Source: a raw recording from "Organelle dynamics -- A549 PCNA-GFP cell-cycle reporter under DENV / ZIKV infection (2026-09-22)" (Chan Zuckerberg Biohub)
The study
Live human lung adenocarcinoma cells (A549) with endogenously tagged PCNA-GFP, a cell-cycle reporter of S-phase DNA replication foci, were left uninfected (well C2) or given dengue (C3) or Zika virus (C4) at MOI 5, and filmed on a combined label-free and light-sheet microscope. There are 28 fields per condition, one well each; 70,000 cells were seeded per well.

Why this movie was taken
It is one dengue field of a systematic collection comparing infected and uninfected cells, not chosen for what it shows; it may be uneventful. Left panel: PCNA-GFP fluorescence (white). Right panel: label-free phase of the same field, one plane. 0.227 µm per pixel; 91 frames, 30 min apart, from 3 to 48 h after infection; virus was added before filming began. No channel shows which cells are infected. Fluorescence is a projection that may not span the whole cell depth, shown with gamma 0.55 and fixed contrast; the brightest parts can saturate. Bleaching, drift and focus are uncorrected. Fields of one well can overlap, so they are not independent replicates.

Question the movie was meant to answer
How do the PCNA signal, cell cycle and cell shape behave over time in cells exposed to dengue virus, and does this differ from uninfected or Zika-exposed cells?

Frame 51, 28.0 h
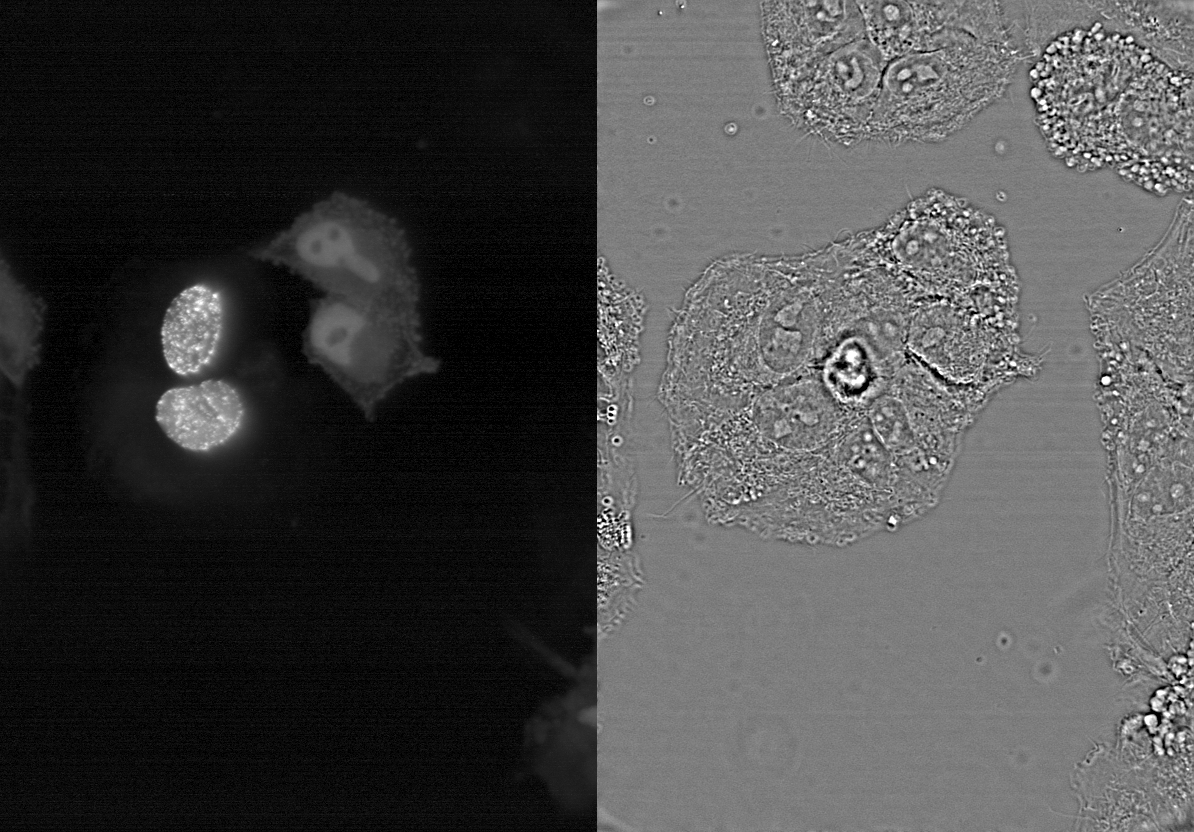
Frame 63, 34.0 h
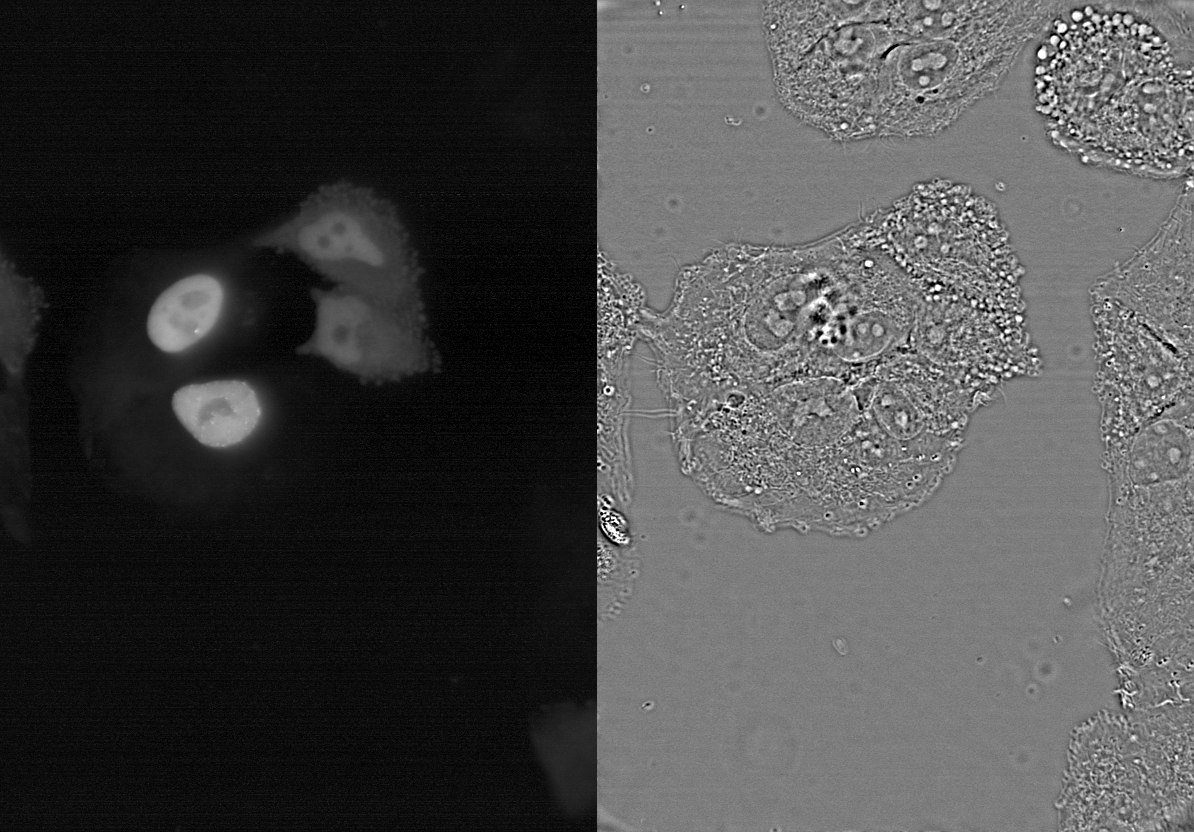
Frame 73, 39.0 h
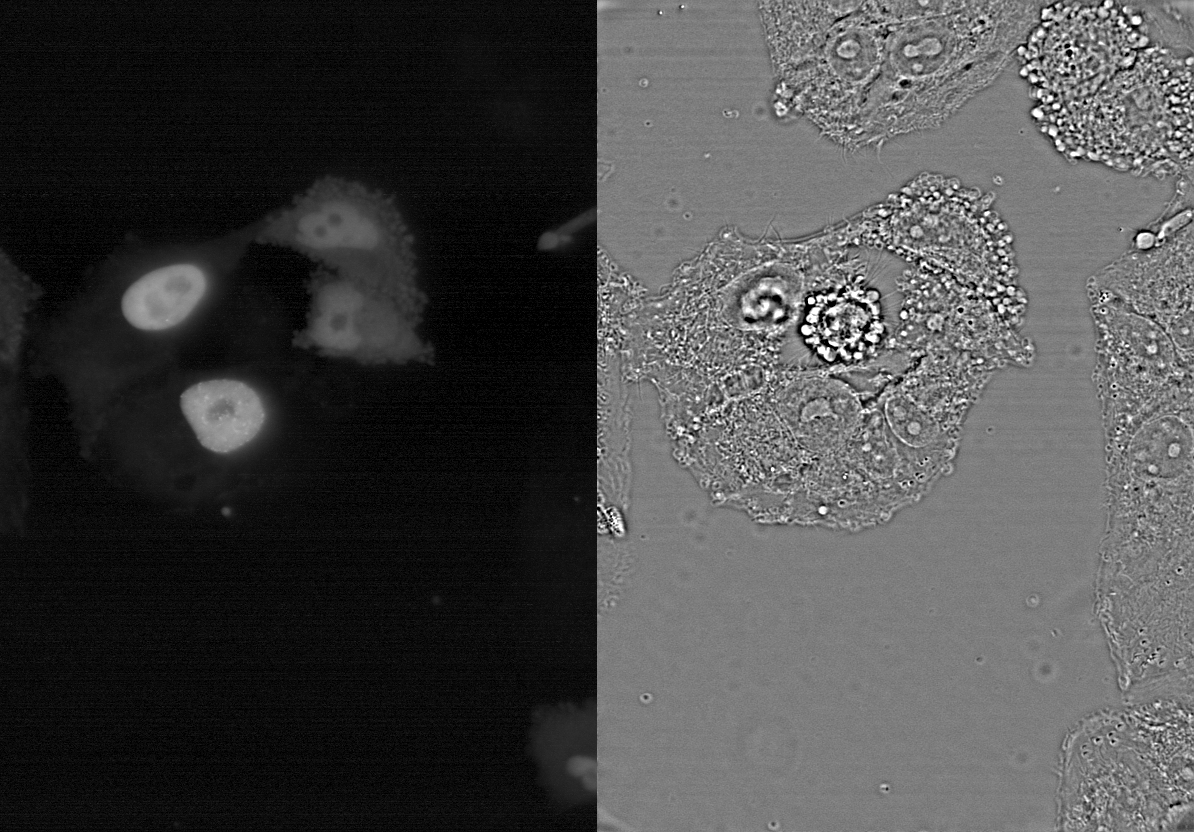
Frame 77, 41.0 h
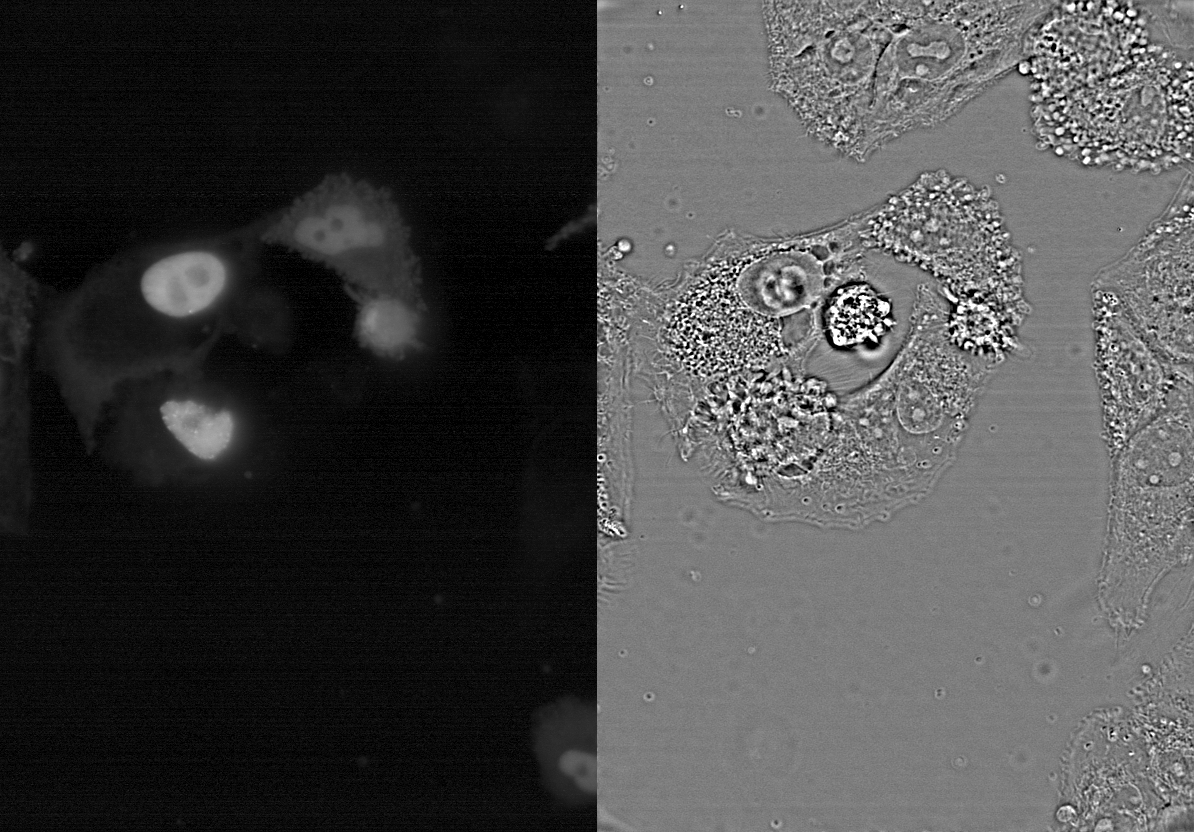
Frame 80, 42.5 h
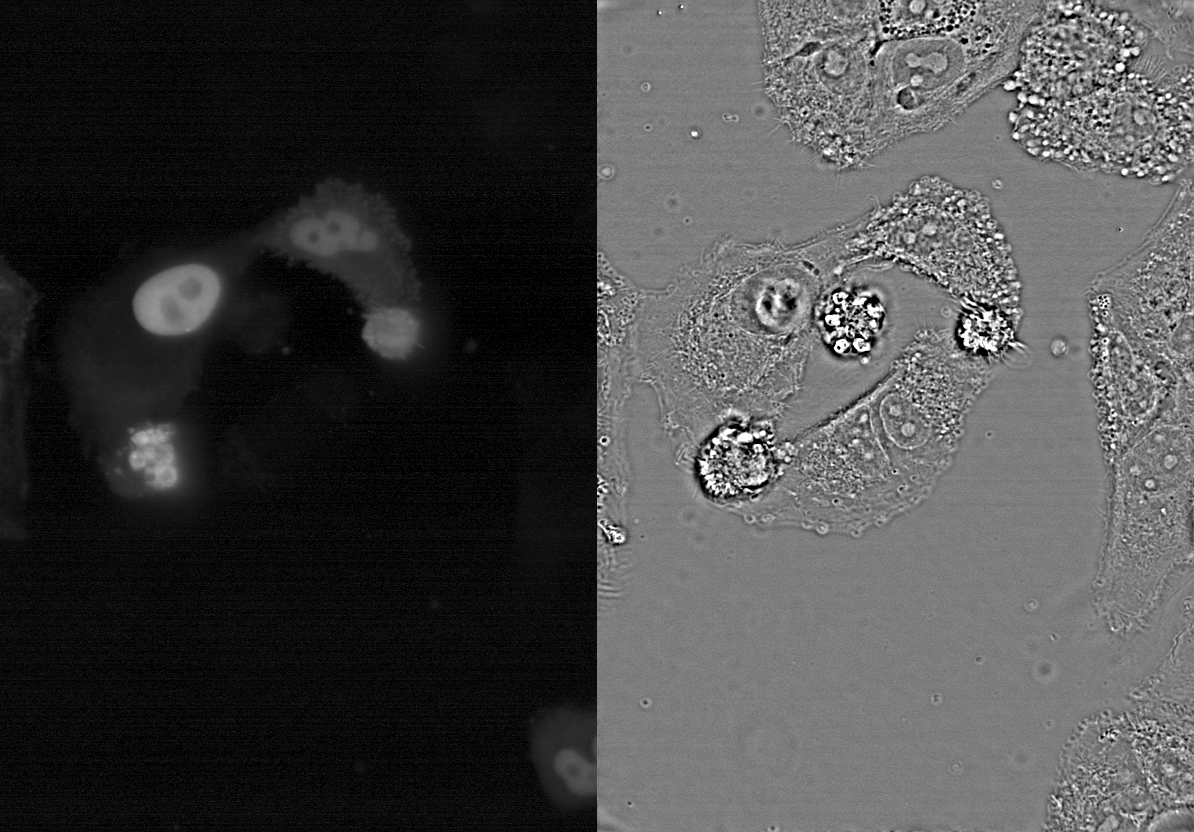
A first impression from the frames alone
One nucleus loses its S-phase foci without showing the late-S pattern, keeps micro-foci, then dies. Seen: at 28.5 h both nuclei carry many foci. By 30 h the upper shows the expected coarse, sparse late-S clusters, while the lower is already mostly diffuse with tiny residual points. It keeps these points until it collapses at about 41 h. The first S-phase cell (10.5 h) and the upper neighbour both passed through a large-focus stage. Established: late-replicating heterochromatin normally gives a few large PCNA foci before unloading. Inference: the lower cell may have unloaded PCNA early, leaving DNA under-replicated or under repair, rather than completing S. If so, the clear loss of foci at 30 h is an S-phase failure and not an S/G2 transition. A late stage shorter than 30 min or lying outside the imaged depth is the main alternative.

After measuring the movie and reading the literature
Replication foci lost early before one cell's death
In a dengue-exposed well, one cell's DNA-replication foci faded over about two hours without the large foci that normally end DNA copying, and it died 11 hours later without dividing; 4 of 11 nuclei tracked in that well (three in one field) and 0 of 11 uninfected nuclei did this, too few to blame the virus.

No test here can show unfinished DNA, arrested forks or infection in this cell: that needs EdU, RPA, viral antigen and raw z-stacks. What follows is what the images show.

Two neighbouring cells entered S phase at 11.0 and 13.0 h and carried PCNA foci for about 18 hours. The upper nucleus ended S as usual: its foci merged into fewer, larger, brighter clusters at 30-30.5 h and were almost gone by 31 h. In the lower nucleus, from 29.5 h, foci became smaller, fainter and fewer, and by 31 h it was nearly even. This holds at three thresholds, and the nuclear level barely changed, so bleaching is not the reason.

Is the missing stage unusual? All 11 uninfected nuclei showed it, for 1-2.5 h. In the dengue well 4 of 11 nuclei lacked it: this one and three of six in field 0092; 0 of 2 did in field 0106. That gives p about 0.09 with nuclei that are not independent, so a dengue effect is a suggestion only. Three of the seven ordinary dengue exits showed the stage in just one frame, so a very brief stage is unlikely but not excluded. One field-0092 nucleus lost its foci, regained them 2.5 hours later, lost them again and died; a second briefly regained weak foci and appears to die; the third was alive at 48 h. These three stopped at a lower foci contrast than the index and may be a different event.

The first reader missed the cytoplasm. From 28.5-29 h vacuoles swelled around this nucleus, peaked near 30.5 h and shrank by 32.5 h, while the nucleus lost a fifth of its area. I infer a whole-cell crisis that stopped replication, but the other three nuclei had no vacuoles at loss, and uninfected cells also show vacuoles. Debris against this cell is another possible trigger.

The small foci are not held until death: they fade to near zero at 33 h and a weak set returns from 34 h. The cell collapsed at 41 h without dividing.

Against interruption: S had lasted as long as in the neighbour, so a weak but completed late S remains possible. The projection may not span the cell; the sharp neighbour argues against lost focus but cannot exclude one nucleus moving in depth, and an earlier dip at 28.0 h did recover.

Hydroxyurea is known to strip PCNA from forks reversibly (PMC11765805) and to erase late-S patterns although cells finish S (PMC3447815). What is left as new is the setting, live dengue-exposed cells; ten limited searches found no such report.

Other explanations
1. Late S completed with abnormally small or faint foci (0.2). For: S length matches the neighbour. Against: none of the 19 ordinary exits looked so; shrinkage and vacuoles at the same time.
2. Late stage shorter than 30 min (0.08). For: 3 of 7 ordinary dengue exits show only one frame above cv 0.4. Against: the index was sampled four times during its decline (f54-f57) with foci shrinking each time rather than enlarging.
3. Focus or projection depth (0.1). For: the archive's projection may miss depth; vacuoles could lift the nucleus; the f51 dip recovered. Against: the neighbour about 18 µm away has sharp foci in the same frames, nucleoli are clear, and foci do not return when the vacuoles go. In 0092, neighbours keep cv 0.2-0.5 while affected nuclei lose theirs. Neighbours do not exclude one nucleus moving in depth.
4. Bleaching or saturation (<0.02). Median nuclear level 0.414 to 0.404 (f53-f55); saturation affects the upper nucleus.
5. Cause other than dengue: light damage or the dead-cell debris lying against this nucleus at 26-29 h. Not excluded. No such foci loss in 11 uninfected nuclei under the same imaging.
6. Returning micro-foci as repair sites or stalled-fork remnants: undetermined.

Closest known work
NEAREST: PMC3447815 (opened): live endogenous PCNA in HeLa; low-dose hydroxyurea abolishes mid- and late-S patterns while cells slowly finish S. Same: missing late pattern. Differs: a drug from the start of S, and cells complete the cycle; here foci vanish partway and the cell dies. It warns that missing late foci need not mean S failed.
PMC11765805 (opened, passages): hydroxyurea removes PCNA from forks with a half-time of about 2 min and PCNA returns on restart. Same: reversible loss of foci, as in one field-0092 nucleus. Differs: drug, no virus; the index lost foci over 1.5-2 h, far slower.
LEFT AS NEW: only the setting, live dengue-exposed cells, with a vacuole burst at the time of loss in 1 of 4 nuclei.
PMC9606669 (opened, passages): Zika and DNA-PKcs in A549, citing double-strand breaks in neural progenitors; no PCNA or S-phase imaging in the passages read.
PMC9640912 (opened, passages): live dengue reporter with gradual ER expansion; no replication readout in the passages read.
PMC8121593 (abstract only): dengue-induced vacuoles in monocytic phagocytes.
Hammack 2019 (Zika DNA damage response in neural progenitors): known only from the reference list; opening it returned a wrong paper, so not read.

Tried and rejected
The first run of the segmentation script printed nothing and was rewritten. Vacuoles as a regular partner of foci loss: rejected, 1 of 4 nuclei; honeycomb vacuoles also occur in other dengue, Zika and uninfected cells. Sampling gap as explanation: made less likely, not excluded. Detector limits: the tracker drops nuclei that touch or leave the frame, and event 7 is the same nucleus as event 6, so counts are of nuclei found, not all cells. The four atypical nuclei were picked by the same exit rule as the rest but judged by me knowing the condition. Fates of ordinary-exit nuclei were not followed systematically, so death after loss has no matched comparison.

